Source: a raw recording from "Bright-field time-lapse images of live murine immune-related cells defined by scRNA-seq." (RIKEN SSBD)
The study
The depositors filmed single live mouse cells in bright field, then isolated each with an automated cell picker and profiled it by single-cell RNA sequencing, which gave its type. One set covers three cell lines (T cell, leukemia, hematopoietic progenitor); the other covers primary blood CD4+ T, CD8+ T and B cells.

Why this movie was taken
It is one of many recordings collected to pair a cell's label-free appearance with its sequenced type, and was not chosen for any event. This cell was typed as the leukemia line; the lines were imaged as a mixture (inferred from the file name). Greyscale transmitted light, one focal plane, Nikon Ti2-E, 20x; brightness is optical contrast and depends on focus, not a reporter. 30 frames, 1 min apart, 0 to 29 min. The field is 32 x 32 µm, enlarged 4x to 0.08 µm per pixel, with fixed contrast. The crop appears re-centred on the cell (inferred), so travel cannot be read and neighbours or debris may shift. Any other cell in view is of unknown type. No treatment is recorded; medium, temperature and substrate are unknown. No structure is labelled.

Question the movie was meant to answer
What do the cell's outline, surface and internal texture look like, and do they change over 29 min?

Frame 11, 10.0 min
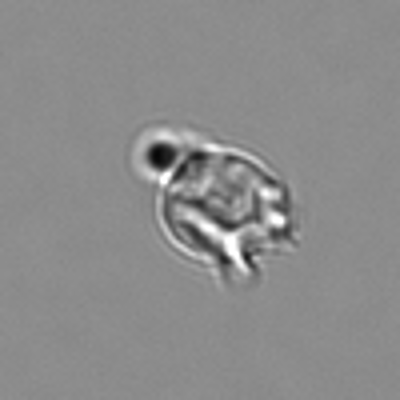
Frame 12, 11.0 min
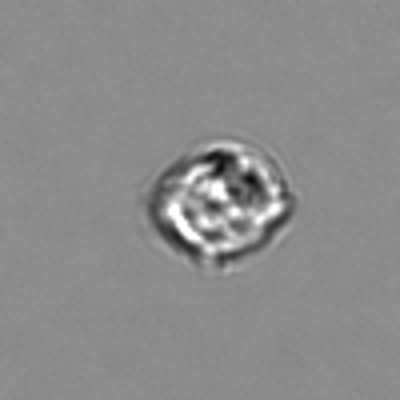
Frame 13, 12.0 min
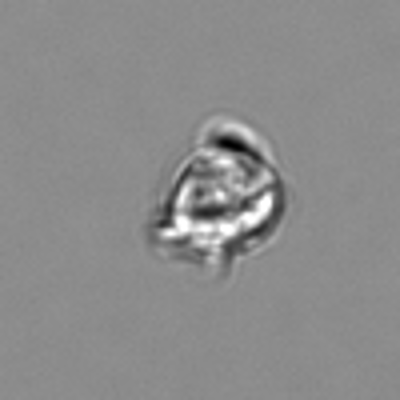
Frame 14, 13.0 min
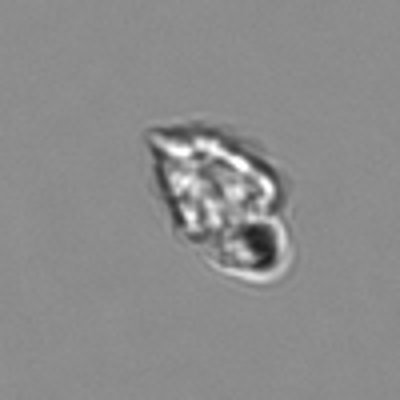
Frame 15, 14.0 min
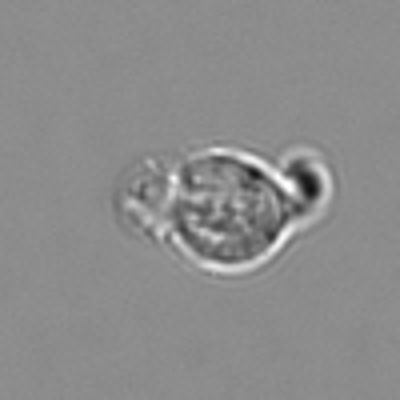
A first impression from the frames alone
The rear sticks while the body keeps moving, so locomotion becomes pivoting and crossing over the cell's own tail. Measured against the background grain in the notes, the knob moves less than 1 µm per minute at 12-16 and 19-21 min while the body shifts by up to 8 µm in a minute. The body passes from one side of the knob to the other twice (11-13 and 20-21 min) and swings about it at 14 and 23 min. Body movement therefore does not stop when the rear is held; only net progress does. In migrating T cells, Rho signalling is needed to detach the rear, so uneven release is plausible. Repeated crossing over the held tail is a less expected outcome than simple stretching.

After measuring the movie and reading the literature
Leukemia cell turns around its nearly stationary tail
In one movie a crawling mouse leukemia cell moved back past its own tail knob twice while the knob barely moved; a tail simply dragged on a short leash would do this, but sticking to the dish was not tested.

White blood cells crawl with a broad front and a narrow tail, the uropod, which must let go of the surface for the cell to advance. The first reader saw a leukemia cell whose tail knob stuck while the body moved round it.

First the limits. This is one cell, sampled once a minute in bright field. Adhesion, contractility and substrate were not tested and cannot be from these files, so the cause is open.

The movement is real. Each frame is a re-centred crop, which could fake such a pattern, but background grain gives clear shifts for every minute that agree across 176 frame pairs to within 0.6 µm. In dish coordinates the knob moved under 1 µm while the body moved over 5 µm in 4 of 29 steps; 2 of 24 remain when frames with a hidden knob are left out. The body changed side of the knob twice, but the passage itself falls between frames or while the knob lies within the cell outline.

The idea that the rear sticks is partly supported: the knob is nearly still, though not throughout, since it jumped 6.7 µm at 17 min. Sticking need not be regulated. A tail dragged on an 8.5 µm leash predicts its next position with 1.44 µm mean error; a tail moving rigidly with the body gives 4.19 and shuffled turns at least 3.80. Trained only outside 11-24 min, the leash predicts that period with 1.08 µm error. But close rivals survive. A model with a switched hold gives 1.54 and a rod 1.70; every one of the 8 slack steps lies in the period in question, so slack and sticking coincide. Separation is not larger when the knob is still, so there is no sign of the stretched rear of failed detachment. I favour a slack dragged tail, at about 55%, over regulated sticking, at about 30%. The knob may also be a carried particle.

Body speed hardly changes from 10 min, but turns are large and net travel drops. Whether the tail provokes the turns is not shown.

Crossing was seen in 0 of the 5 other movies opened. One leukemia cell, plate1_10, swung about a tail tip moving 1.2-1.4 µm per minute, but there the rod fits better than the leash. The other four have no trailing tail and do not test it.

The record reports none of this and its paper was not found. The nearest paper opened, PMC3808352, describes anchored, elongating uropods when contraction fails; U-turns with polarity kept are also known (PMC8595366). What is left is a small example: two side changes past a nearly still tail in one cell.

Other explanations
(a) Regulated rear adhesion switched on during 10-23 min (about 30%). For: knob nearly still over 12-16 min, then a 6.7 µm jump; body 7-9 µm away at 14-16 min before it; two-state model nearly as good (1.54 vs 1.44); slack and held periods coincide, so it cannot be separated from slack. Against: no extra separation when held (mean 7.5, max 9.1 µm; 8.1 and 9.2 when moving).
(b) Knob is debris or a particle carried by the uropod (about 30%, compatible with either). For: round, compact, very dark in focus at 19-20 min. Against: a neck joins it at many times; plate1_10 has a dark tapering tail. Not decided.
(c) Registration or crop artefact (under 3%): sharp and additive shifts.
(d) Identity lost while hidden, new tail formed near the old place (about 10%): distances 10 to 13 min 1.9 µm, 20 to 22 min 3.1 µm. The 14 and 20 min holds do not depend on hidden frames.
(e) Stage movement: would shift knob and body together; would need to cancel true knob travel (inference, unlikely).

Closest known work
Nearest: PMC3808352 (opened, passages), neutrophils lacking filamin-A: Rho and myosin retract the uropod; it also cites that with myosin light chain kinase inhibited the uropod stays tightly anchored and elongates as a new leading edge extends. Same: rear held while front moves. Differs: perturbed, elongating cells; here untreated as recorded, not elongated, and the body changes side of the tail.
PMC8595366 (opened, passages): polarized neutrophils often steer the original front in a U-turn; tail position not reported in passages read.
PMC10553818 (opened, passages): U-turns on rear stimulation in HL60; same remark.
PMC3174955 (opened, passages): bacteria and latex beads carried to the uropod; bears on rival b.
PMC2808253 and PMC7010256 (not opened; abstracts): T-cell uropods and Rho/ROCK; CLL cell fronts and uropods.
Left as new: only the measured 2 side changes past a nearly still tail, in 1 cell.

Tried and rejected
Rigid, static, directly-behind, random-bearing and shuffled-turn tails: clearly worse in the main movie. Rod and two-state models: only modestly worse (1.70, 1.54 vs 1.44), so not rejected; the rod is better in plate1_10. My first claim that the leash works equally outside the window, so no stuck phase is needed, was withdrawn: no slack steps occur outside 11-24 min. In plate1_10 tip tracking failed at 7 min and registration at 24-25 min; those steps were left out (26 used). Its near-zero steps at 3 and 28 min are limited by pixel-level tip picking. Early body tracks of plate1_10 and plate2_63 contain registration jumps and were not used for rates.

